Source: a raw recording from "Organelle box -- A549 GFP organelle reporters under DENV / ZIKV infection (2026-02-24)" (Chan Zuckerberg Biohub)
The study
Live human A549 lung adenocarcinoma cells, each well carrying one GFP-tagged organelle marker, were imaged every 6 h on a spinning-disk confocal in two uninfected wells, a Dengue virus well and a Zika virus well.

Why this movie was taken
It is one field of several from the Zika virus well (D1) with the MAP4 marker, part of a collection for comparing organelles across conditions. It was not chosen for what it shows and may be uneventful. Left panel: GFP-MAP4, marking microtubules, as the archive's maximum projection, which may not span the whole cell depth (gamma 0.7, fixed contrast; the brightest parts can saturate). Right panel: label-free phase of the same field, one plane. Scale 0.352 µm per pixel. Only 4 frames, at 0, 6, 12 and 18 h after the first frame. Filming began a few hours after virus was added; exact delay and dose are not given. No channel reports which cells are infected. Cells can move, divide or detach unseen between frames. Bleaching, drift and focus are uncorrected. Fields of one well may overlap and are not independent replicates.

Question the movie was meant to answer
Do the MAP4 signal, cell shape or cell number change over 18 h in a Zika virus well, and how does this compare with uninfected and Dengue virus wells?

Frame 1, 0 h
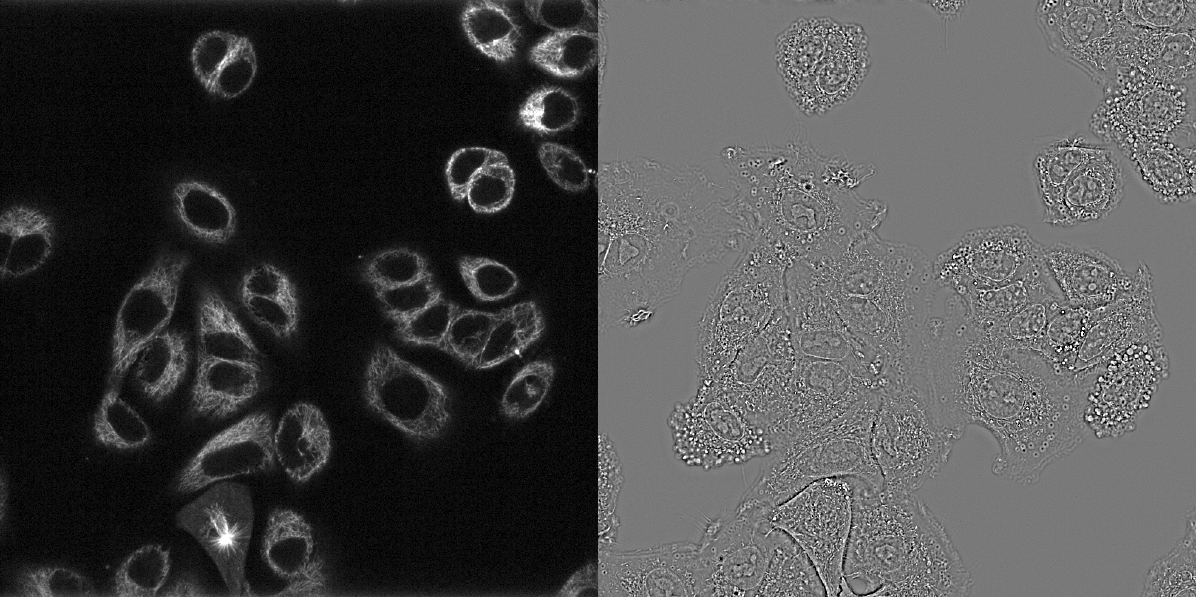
These A549 lung carcinoma cells are growing as loose epithelial islands. Their microtubules carry cargo, position organelles and, at division, rebuild into the spindle. MAP4 binds along and stabilises microtubules, so GFP-MAP4 reports both the filaments and any unbound pool. Zika virus replicates on ER membranes; in other infected cells, microtubules and intermediate filaments reorganise into a cage around these sites, and the ER can later swell into vacuoles. The experiment asks whether such remodelling, or cell loss, appears over 18 h.

For now, most cells are in interphase, with dense, fine microtubule networks wrapped around nuclei that exclude MAP4. In phase, many cells are flat and spread with thin lamellae beyond the MAP4-rich region, where microtubules may be sparse or lie outside the projected depth. One cell is in mitosis: its interphase array is gone, MAP4 is diffuse in the cytoplasm, and an intense aster sends fibres to one side. This is probably a tilted or still-forming spindle, though a monopolar one is possible.

A few cells are packed with granules or vesicles, and some nuclei are indented by microtubule-filled cytoplasm or look paired. Early infection could contribute, but stress or ordinary A549 variation could too, so this frame serves as a baseline without identifying infected cells.

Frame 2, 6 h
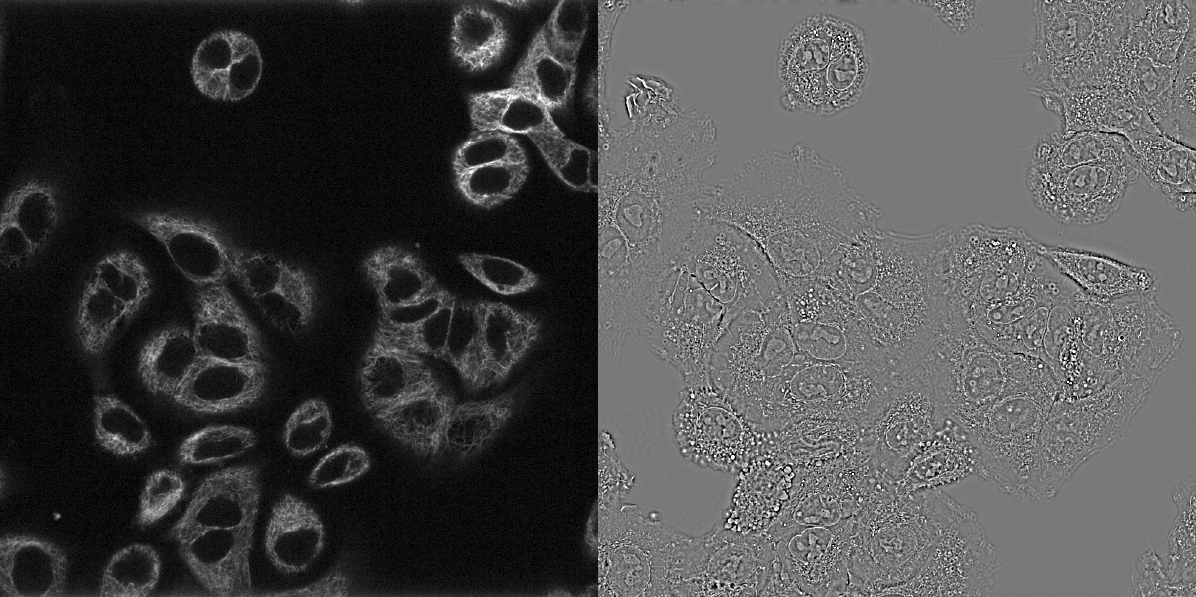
The cells are still migrating, spreading and probably dividing, with no field-wide collapse of their microtubules. The earlier mitotic array is gone: where that cell stood, two small nuclei now lie side by side in a fine interphase network with a thin MAP4-lined partition between them. This probably means it completed mitosis, which makes a lasting monopolar arrest less likely. However, the pair could be two daughters or one binucleate cell, and 6 h is too long to trace it with certainty.

In phase, the central islands now form a more continuous sheet, and cells cover about 67% of the field, up from 58%. A cell at the sheet's upper margin has spread a broad, smooth lamella where the edge was ragged, probably through actin-driven protrusion. Granular, contracted cells change place or state within hours. The heavily bubbled cell at the right margin of the sheet is no longer there and flat, spread cells occupy its site, so it respread, moved or detached. Meanwhile two compact cells with tight MAP4 rings, one bubbled, now sit on either side of the lower sheet where none stood at baseline; they contracted, divided off or moved in. Nuclear indentations persist, but they were present at baseline and do not identify Zika remodelling. No clear wave of rounding or cell loss is visible.

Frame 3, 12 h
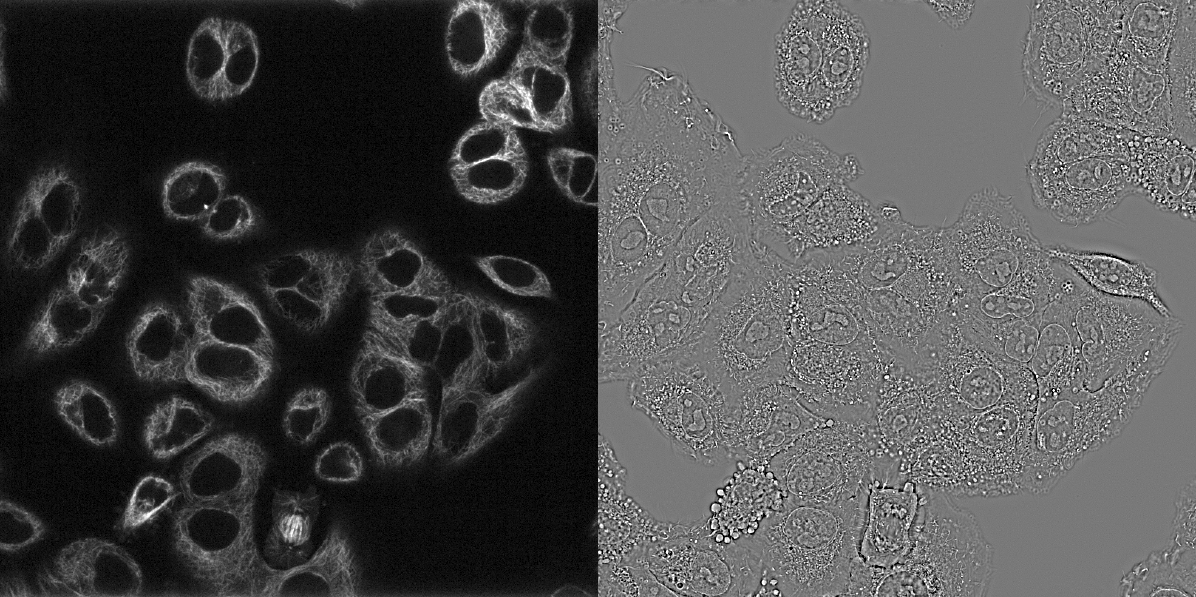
The population is still dividing while some cells reorganise the space around the nucleus. Low in the central sheet, a cell in interphase at 6 h has retracted and built a bipolar spindle: thick parallel MAP4-coated bundles, with a separate aster beyond one end. Phase shows a dense mass at each end of the bundles, as expected if separated chromosomes flank a central spindle, so anaphase is likely even without a chromosome marker. At the upper margin, the cell with the broad lamella is replaced by two adjacent cells with a bright MAP4 dot between them, probably daughters and a midbody remnant. In the upper right island, a rounded cell with densely coiled microtubules now presses into its neighbour.

In several small cells, a microtubule-filled pocket presses more clearly on one side of the nucleus. Zika replication sites cluster on one side of the nucleus within a microtubule cage in about 80% of infected A549 cells by 24 h (PMC13288479), but an ordinary centrosome-Golgi region looks similar, and such indentations existed at baseline. One vesicle-packed cell has become more compact, with denser MAP4 and a bubbled outline. This suggests contraction or stress; death is not shown, because cells of the same appearance occur in the uninfected wells. Other granular cells have flattened, so granularity alone does not predict loss, and there is no field-wide collapse.

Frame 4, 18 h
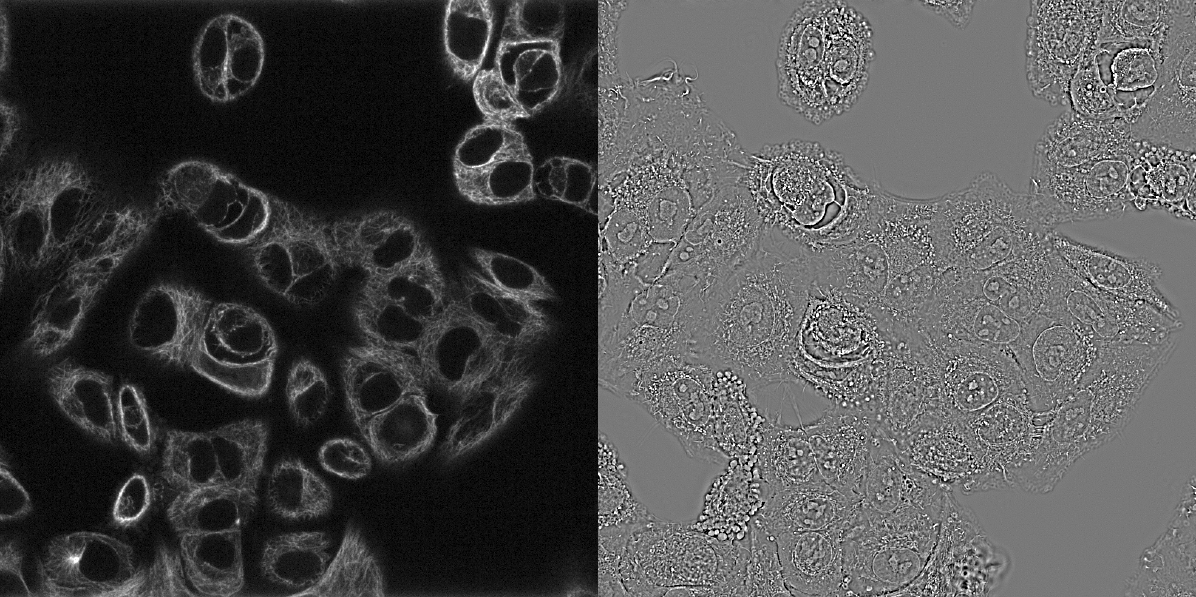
Several cells are now reorganising deeply, while their neighbours keep fine interphase microtubule networks. In a central cell, the upper pair and a cell in the upper right island, crescent-shaped, MAP4-poor spaces lie between a MAP4-lined round body and a MAP4-rich outer rim, with matching sharp borders in phase. In the upper right, the inner body contains what looks like its own nucleus, and its neighbour had been pressed inward 6 h earlier. These nested bodies therefore resemble one cell engulfed by another (entosis), with a fluid-filled space around it. Giant vacuoles pushing microtubules aside are the alternative: Zika causes ER-derived vacuolation in other cells (PMC6971992). Without ER, membrane or viral markers neither is established. Beside the central cell the sheet has torn or retracted, leaving a bare gap about 30 µm long crossed by fine retraction fibres.

The bubbled cell persists as a narrow MAP4 ring, and a second compact, bubbled cell lies just above it; a small cell that stood nearby at 12 h is missing, so it may have moved and contracted. Division continues: two interphase cells occupy the spindle site, probably daughters. Beside them, four nuclei of about 120 µm² replace two of about 200 µm², with a MAP4 dot near the lower two, so another division is likely unless neighbours moved in. A bright aster beside an intact nucleus near the lower margin marks an active centrosome, perhaps before mitosis. The change is patchy and cannot be attributed to Zika from this field alone.

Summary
A549 cells use microtubules to organise their cytoplasm and, when they divide, rebuild them into a spindle. GFP-MAP4 follows both states. At 0 h most cells held fine interphase networks around MAP4-excluding nuclei, and one cell had a bright mitotic aster. By 6 h two nuclei in an interphase array occupied its site, probably after division, and the islands were merging into a sheet through spreading and migration. At 12 h another cell had a bipolar spindle, probably in anaphase, and a probable daughter pair at the upper margin shared a MAP4 dot, perhaps a midbody remnant. By 18 h interphase cells occupied the spindle site, four small nuclei stood beside it where two larger ones had been, and another aster had formed near the lower margin. Meanwhile, a central cell, the upper pair and a cell in the upper right island had nested round bodies with MAP4-poor crescents and sharp phase borders, and a gap had opened in the sheet beside the central one. Compact, bubbled cells also persisted, but most neighbours kept ordinary networks.

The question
Partly answered. MAP4 organisation changes in individual cells: mitosis at 0 and 12 h, and nested bodies at 18 h. There is no field-wide collapse; MAP4 brightness within labelled areas falls about 10% over 18 h, within the 2–19% fall in three uninfected fields, so no Zika effect on intensity is visible. Cell cover rises from about 58 to 74%, against 56–66% to 75–92% in the uninfected fields, and nuclei counted by eye rise from about 34 to 44. There is thus no net loss, although division, migration and cells crossing the field edge cannot be separated. Bubbled cells with narrow MAP4 rings also occur in uninfected wells. Nested bodies as clear as these were absent from the three uninfected fields at 18 h, whereas one stood in the Dengue field and crescent-shaped spaces in a second Zika field. That is a lead, but the fields are few and infected cells are not identified, so no change can be attributed to Zika.

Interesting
1. The nested bodies at 18 h may be cells inside cells. Two neighbouring cells or nuclei lay at each site at 12 h; in the upper right one was already pressed into the other, and the upper pair probably came from a recent division. Mitosis can drive entosis in other cancer cell lines (PMC5505699), but the central pair were neighbours from 0 h, so division need not explain them. Confidence is moderate for the upper right and central bodies and low for the upper pair; viral vacuoles remain possible. Membrane, ER and viral-antigen labels with z-stacks every 10 min, in matched uninfected wells, would distinguish them.

2. The isolated upper cell keeps two nuclei separated by MAP4-rich cytoplasm from 0 to 18 h. It could be a stable binucleate cell after failed cytokinesis, or two daughters tightly joined. I am confident in the persistence, not the cause. Membrane and DNA labels would decide.

3. Bubbled cells appear in phase from 0 h and in uninfected wells, so they need not reflect viral damage, and the second one at 18 h could have moved in or changed there. In one uninfected field a bubbled cell with a tight MAP4 ring at 6 h gave way by 12 h to a larger granular cell with a broader network, so the state is probably reversible. Caspase and membrane-permeability reporters, plus viral staining in matched wells, would test this.

